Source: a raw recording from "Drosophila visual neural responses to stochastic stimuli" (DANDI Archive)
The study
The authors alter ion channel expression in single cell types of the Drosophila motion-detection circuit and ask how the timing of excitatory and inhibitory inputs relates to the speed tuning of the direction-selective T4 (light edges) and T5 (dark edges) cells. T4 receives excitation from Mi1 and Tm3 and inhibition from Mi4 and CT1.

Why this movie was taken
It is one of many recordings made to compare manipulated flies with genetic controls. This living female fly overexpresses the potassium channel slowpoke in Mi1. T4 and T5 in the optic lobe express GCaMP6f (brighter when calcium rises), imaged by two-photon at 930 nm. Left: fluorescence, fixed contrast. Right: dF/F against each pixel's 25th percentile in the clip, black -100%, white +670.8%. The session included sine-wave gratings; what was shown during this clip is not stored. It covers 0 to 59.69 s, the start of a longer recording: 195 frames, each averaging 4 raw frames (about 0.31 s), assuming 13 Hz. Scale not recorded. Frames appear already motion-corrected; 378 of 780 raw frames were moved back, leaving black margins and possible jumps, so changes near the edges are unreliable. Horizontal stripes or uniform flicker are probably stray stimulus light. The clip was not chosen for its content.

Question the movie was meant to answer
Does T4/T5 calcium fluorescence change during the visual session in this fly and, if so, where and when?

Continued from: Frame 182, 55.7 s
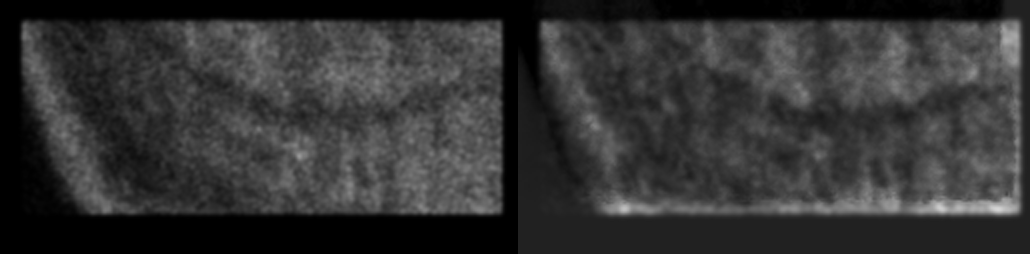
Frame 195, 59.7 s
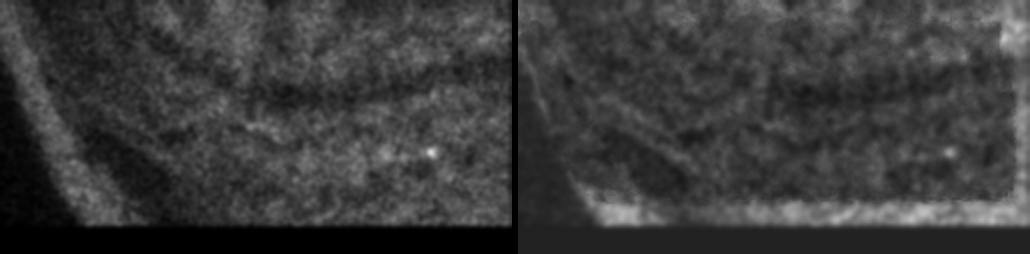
T4/T5 show no clear calcium response at the end of this clip; the focal plane probably drifts through different parts of their arbor. Both territories and the marginal band brighten together by about a third to 57.2 s, the highest level of the clip, and decline again by 59.1 s. The gap stays dark and its borders sharpen as this happens, so a sharper, more strongly labelled plane explains the rise better than calcium in every cell. The clump just below the gap brightens at 56.3 s with the same sharpening, remains recognisable through 57.8 s and is lost by 58.5 s, again favouring a strongly labelled terminal or neurite.

Between 56.9 and 57.8 s, regularly spaced striations run across the lower territory and into the gap. They are probably parallel neurites, a repeat that would suit the known columnar layout of T4/T5. By 58.5 s they fade while thin curved processes appear near the band.

A tiny spot in the lower territory, faint at 58.5 s, is bright at 59.1 s and slightly dimmer at 59.7 s. It could be calcium in one terminal or a neurite seen end-on. Two control flies light up clusters at 58-59.5 s, so a weak response here is possible. Slowpoke's effect cannot be judged without stimulus timing.

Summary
T4 and T5 compute motion direction from the relative timing of their inputs. In T4, excitation from Mi1 and Tm3 meets inhibition from Mi4 and CT1; extra slowpoke in Mi1 probably shortens the excitation T4 receives, while T5 should be less directly affected. GCaMP6f reports the resulting calcium in dendrites and terminals. Here four responses swept through the arbor, each lighting a few neighbouring processes at a time for about a second. Two ran away from the marginal band (11.4-13.5 s and 23.7-25.5 s) and two toward it (34.2-35.1 s and 46.5-47.7 s). The band brightened strongly with the first and third and not with the second and fourth. Other local groups brightened at 21.8-23.1 s, 35.7-37.5 s and 37.8-40.3 s without forming a sweep. Brain movements, at about 6, 15, 36-37, 40-44, 50-51 and 55.7 s among others, shifted position and depth. The whole field also brightened near 44.6 s and 57 s, probably mostly from changes of plane. From 49.8 s I saw no convincing response.

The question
Yes, T4/T5 calcium changes, in brief local waves and not across the whole arbor. The waves start beside the marginal band and run along the lower territory, or run back along the gap's lower border to the band. Four of five other flies, two of them controls, show waves in the same four directions at nearly the same times; the fifth, a dimly labelled control, shows none I could detect. A shared visual stimulus is therefore the likely cause, although what was shown is not stored. The strands at 11.7 and 24.0 s belong to these waves and are not just displaced neurites. The clump at 36.3 s was already there at 35.7 s, and the pair at 44.6 s looks like steady labelling that brightens further at 46.5 s. Responses survive with slowpoke in Mi1, but whether their timing or speed tuning changed is unresolved.

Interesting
1. The sweeps come in two directions, and opposite directions use different depths of the same territory: deep for those leaving the band, along the gap for those returning. This fits adjacent lobula plate layers with opposite preferred directions [PMC6338461]. Confidence is high for the reversal and moderate for the layers, since the first sweep also lit part of the gap border. Labelling single T4/T5 subtypes would test it.

2. The band rises to about 3.5 and 2.5 times the arbor level in the first and third sweeps only. If it is M10, T4 dendrites answered light edges then and T5 alone answered dark edges in the other two. Two controls with the band in view show the same pattern. Confidence is moderate; imaging T4 and T5 separately with known edges would settle it.

3. Groups on both sides of the gap were bright together at 22.8 and 37.8 s, with no matching sweep in other flies. They may be spontaneous activity or local input to layers sharing a retinotopic position. Confidence is low. A calcium-insensitive red marker would expose focus changes, and repeated stimuli would show whether they recur.

